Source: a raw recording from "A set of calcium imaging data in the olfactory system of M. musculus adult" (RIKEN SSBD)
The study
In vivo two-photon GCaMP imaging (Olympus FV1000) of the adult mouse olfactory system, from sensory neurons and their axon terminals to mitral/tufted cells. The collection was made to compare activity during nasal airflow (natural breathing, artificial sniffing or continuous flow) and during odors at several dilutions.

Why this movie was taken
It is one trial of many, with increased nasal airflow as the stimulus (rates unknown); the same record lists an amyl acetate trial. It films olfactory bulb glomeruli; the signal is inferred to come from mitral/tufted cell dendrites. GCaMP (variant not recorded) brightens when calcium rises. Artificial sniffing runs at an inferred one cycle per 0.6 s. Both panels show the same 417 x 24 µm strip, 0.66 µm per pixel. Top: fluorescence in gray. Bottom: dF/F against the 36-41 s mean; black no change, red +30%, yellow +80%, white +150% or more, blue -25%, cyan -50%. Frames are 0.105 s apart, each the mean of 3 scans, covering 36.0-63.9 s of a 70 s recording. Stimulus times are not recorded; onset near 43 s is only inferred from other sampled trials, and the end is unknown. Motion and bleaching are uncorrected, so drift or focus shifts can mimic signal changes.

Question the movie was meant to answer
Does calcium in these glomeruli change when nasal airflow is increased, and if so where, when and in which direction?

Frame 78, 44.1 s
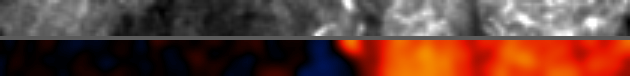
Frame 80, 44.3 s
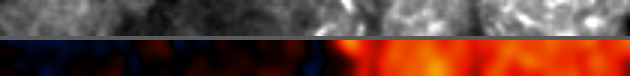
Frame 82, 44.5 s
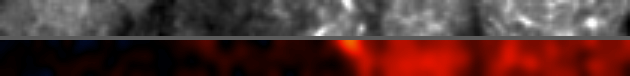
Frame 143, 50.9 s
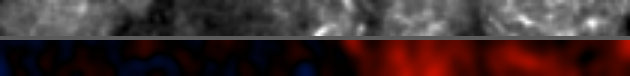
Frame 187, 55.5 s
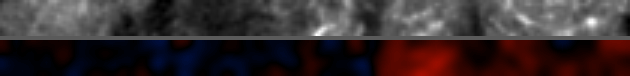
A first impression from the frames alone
The offset drop suggests the apparently recovered glomerulus was still being driven. Seen: by 52-55 s the end glomerulus cycles around its pre-stimulus level, as if its response were over, while the neighbour stays about 10% up. From about 55.6 s both fall within about 1 s, to about 12% and 7% below rest. The drops are similar (roughly 13 and 17 points) although only one glomerulus still looked active. Inference: if this is stimulus offset, the end glomerulus was still receiving airflow drive, cancelled by a slow opposing process (axonal adaptation, presynaptic inhibition or dendritic hyperpolarisation). A return to baseline would then be a balance, not a loss of response, and the undershoot would expose the opposing term. A focus step at 55.6 s is the main rival.

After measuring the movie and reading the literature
Airflow still drove a seemingly recovered glomerulus
In one recording of a mouse's smell centre, a unit whose response to stronger nasal airflow seemed nearly over dropped well below its starting level when the stimulus apparently ended, so it was probably still being driven; why it then stayed low is unknown.

What is missing comes first: valve times, a reference dye, varied stimulus duration and a second airflow trial are needed and cannot be had here. One test run for this report went against my earlier reading (below).

Seen, in one movie: airflow brightened two glomeruli from about 43.3 s. The end glomerulus then decayed with a 2.4 s time constant to 1.4% above rest by 52-55 s, while the neighbour stayed 9.4% up. Starting at 55.5 s, 2 of 2 fell by similar amounts, 13-15 and 15-17 points, to 12.6% and 6.6% below rest. In each, 11 of 11 later sniff cycles lay below every pre-stimulus cycle.

The fall has a calcium-like half-second decay and not a one-frame step; left and dark fields do not move with it. Lateral drift is about 0.1 um, with a slight loss of image correlation across the strip; axial tilt of the right side is not excluded. Three-scan averaging, smoothing and color coding could not create it: the ungraded gray panel shows the same fall, larger in percent. The 28 s excerpt hides any recovery after 64 s. In the amyl acetate trial the left glomerulus's odor response ends at about the same time, so stimulus offset is the natural reading. A fall at offset means that the glomerulus was still driven, which I put at about 80%.

Why it went below rest is inferred only. The sniff rhythm of the end glomerulus shrank to 0.57 of rest after offset, which I had taken as reduced sensitivity rather than a subtractive brake. But across both trials the rhythm follows mean calcium on one line; fitted without the airflow post state, that line predicts 0.59. The rhythm therefore adds no evidence on mechanism.

Other results count against a simple adaptation story. There is no recovery over 8 s in the end glomerulus, though the response decayed in 2.4 s. The undershoot does not follow onset amplitude (r = 0.08). And in the odor trial the same glomerulus, suppressed rather than excited, also ended 8.1% low. A flow set lower after the stimulus than before remains a serious rival (about 27%).

The nearest opened paper is PMC4585128, where odor habituates glomerular responses for minutes through the periphery; PMC3027679 shows that clean airflow drives mitral/tufted firing. Left as new, and not found in print, is an airflow-offset undershoot in a nearly recovered glomerulus. The likely source paper could not be read.

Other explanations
(1) Flow after the stimulus lower than before it (about 27%). For: lower mean, smaller rhythm, no recovery for 8 s in the end glomerulus, similar depression after odor; in rats lower clean airflow lowered mitral/tufted firing (41 to 24 Hz, PMC3027679). Against: no record of such a change; frequency unchanged; neighbour undershoots less and recovers slowly. It would leave continued drive on the plateau true, but not the opposing process.
(2) Gain loss against subtractive inhibition as the opposing process: not separable. A calcium-indicator or firing nonlinearity links modulation to mean under either.
(3) Late fall in tone or background, not caused by the airflow (about 12%). For: the end glomerulus ends low in 2 of 2 trials. Against: sharp fall at 55.5 s, flat left field.
(4) Focus or laser step (about 5%). For: small common drift and slight loss of image correlation after 56 s; no reference dye. Against: 0.5 s exponential, unchanged left and dark brightness, left and middle texture about unchanged. Axial tilt of the right side is not excluded.
(5) Bleaching (under 1%): pre slope -0.13±0.28 and post slope -0.05±0.19 %/s.

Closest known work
Nearest: PMC4585128 (opened in passages): 30 s odor lowers later GCaMP2 glomerular responses to 70% at 1 min, recovered by 6 min, attributed to peripheral adaptation. Same: sensory drive followed by lasting loss. Differs: odor, test pulses, no offset undershoot in the passages read.
PMC3027679 (opened in passages): clean airflow alone drives rat mitral/tufted firing; lower flow, lower rate. Differs: no step offset in the passages read.
PMC13116878 (opened in passages): nostril plugging lowers basal glomerular calcium ratio to 0.78. Differs: no adaptation test.
PMC8369031 (opened in passages): adaptation review; no such undershoot in the passages read.
PMC3578271 (opened in passages): OFF and inhibited juxtaglomerular cells; rebound is upward.
PMC7378796 (opened in passages): sniff-locked GCaMP; no airflow offset in the passages read.
PMC3610170 (opened in passages): sniff changes at offset alter signals; no undershoot in the passages read.
PMC6666155 (Oka 2009): not in the collection.
Left as new: an airflow (not odor) offset undershoot in a nearly recovered glomerulus, n = 1 movie.

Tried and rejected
Rejected as main cause: saturation (0.12% or less), lateral drift, bleaching, one-frame step, color decoding (gray panel agrees), 3-scan averaging (keeps 0.95 of the 1.67 Hz rhythm in all states). Rejected as evidence: my earlier argument that reduced modulation favours gain loss over subtraction; a single modulation-mean line accounts for it. Rejected: recovery with the 2.4 s constant of the decay. The undershoot does not follow onset amplitude (r = 0.08) although the drop does. A first registration script failed and was redone.

